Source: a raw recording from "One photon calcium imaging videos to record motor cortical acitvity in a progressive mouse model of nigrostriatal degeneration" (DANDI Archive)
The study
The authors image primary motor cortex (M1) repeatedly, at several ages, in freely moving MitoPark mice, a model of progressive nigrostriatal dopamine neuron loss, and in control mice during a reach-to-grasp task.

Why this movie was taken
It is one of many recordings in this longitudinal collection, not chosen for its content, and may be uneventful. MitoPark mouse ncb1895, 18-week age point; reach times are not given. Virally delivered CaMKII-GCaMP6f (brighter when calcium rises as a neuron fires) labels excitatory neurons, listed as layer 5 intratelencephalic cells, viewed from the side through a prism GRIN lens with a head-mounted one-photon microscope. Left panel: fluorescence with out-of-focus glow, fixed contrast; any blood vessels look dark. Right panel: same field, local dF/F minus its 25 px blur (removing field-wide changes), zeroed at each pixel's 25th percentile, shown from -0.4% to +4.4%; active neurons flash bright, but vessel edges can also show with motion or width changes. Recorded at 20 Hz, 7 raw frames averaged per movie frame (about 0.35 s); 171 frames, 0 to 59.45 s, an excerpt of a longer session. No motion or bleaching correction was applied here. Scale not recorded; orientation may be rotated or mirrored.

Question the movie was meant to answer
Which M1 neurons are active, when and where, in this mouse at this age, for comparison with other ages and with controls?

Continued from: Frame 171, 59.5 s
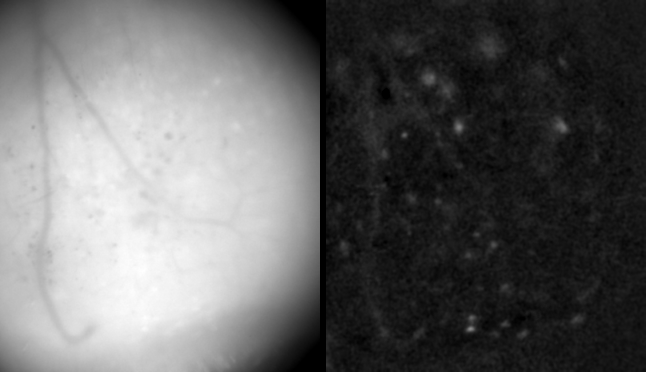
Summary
Excitatory neurons of motor cortex, listed as layer 5 intratelencephalic cells, carry signals to other cortical areas and striatum. When they spike, calcium enters and GCaMP6f brightens, then fades as calcium is cleared. Over this minute the cells fired sparsely and in staggered turns, with usually one to a few strongly active at once. Some bouts were long: the lower cell of the far pair stayed bright from about 9.4 to 20 s, a cell near the fork from about 18 to 23 s, and a tapered cell outside the long vessel from about 48 to 54 s, so all probably kept spiking. Others were brief, such as the group between the vessel branches at 30.8 s, which was nearly gone by 33.2 s; brief responses typically halved in about one second. Strong firing alternated with weaker, scattered states near 30, 43 and 59 s. Several cells lit their apical dendrites along with their somata, as back-propagating spikes could produce. Neurons came back after falling quiet: the fork cell of 0 s fired again from about 6 and 18 s, and probably at 44 s, while a second neuron beside it fired near 41 and 52 s.

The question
The movie answers this partly. It shows which visible neurons were active, where and when, to about 0.35 s. Compact somata, several also bright in raw fluorescence, give the clearest evidence: the fork cell at 0.0 s, the lower far-pair cell at 15.0 s, the deep cell between the branches at 27.6 s, and the cells beyond the slanting branch and outside the long vessel at 45.8 s. The field shifted by well under one soma width, so cells can be followed by position; two fork neurons and three far tapered cells are separable this way. By 59.5 s activity was weak. Broad patches and spots along the hooked-end border remain uncertain because of defocus and movement. Without reach times, or more than single excerpts from other ages and controls, these patterns cannot be tied to movement or dopamine loss.

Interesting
1. Some neurons held high calcium for five to ten seconds. This could mean sustained spiking, perhaps tied to posture or behavioural state, or altered excitability. The persistence is clear, its cause is not. One-minute excerpts from this mouse at 14 weeks and from two control mice had similar typical event widths (about 2 s), with longest events of roughly 12, 5 and 7 s, so long bouts are not peculiar to this age or clearly to parkinsonism. Bout durations should be compared across whole sessions with synchronized behaviour video, and spiking checked electrophysiologically.

2. Dendritic signal was lost before the soma's at about 7 and 9-10 s. Near 7 s the dendrite had fallen to about a quarter of its own peak while the soma kept more than half, so weaker signal alone is unlikely to explain it, and slower somatic kinetics are known in other layer 5 cells (PMC6974354). During the long far-pair bout, the dendrite instead came and went with swells in the soma's raw signal. Confidence is moderate, since the soma clips and background differs between compartments. Fast two-photon imaging, with traces normalized to each compartment's peak and noise, could settle this.

3. Small groups sometimes rose or fell together. Two small deep cells fired together near 3.5 and 5.2 s and within about 1 s of each other near 17 s, more often than time-shifted traces would predict, yet one fired alone at 9.8 and 13.3 s. The group between the branches near 30.8 s also shared its time course. Shared input may therefore be partial or flexible. Confidence is low, since events are few and shared out-of-focus light remains possible. Motion-corrected, demixed traces from the whole session could be tested against time-shuffled data and aligned to reaches.

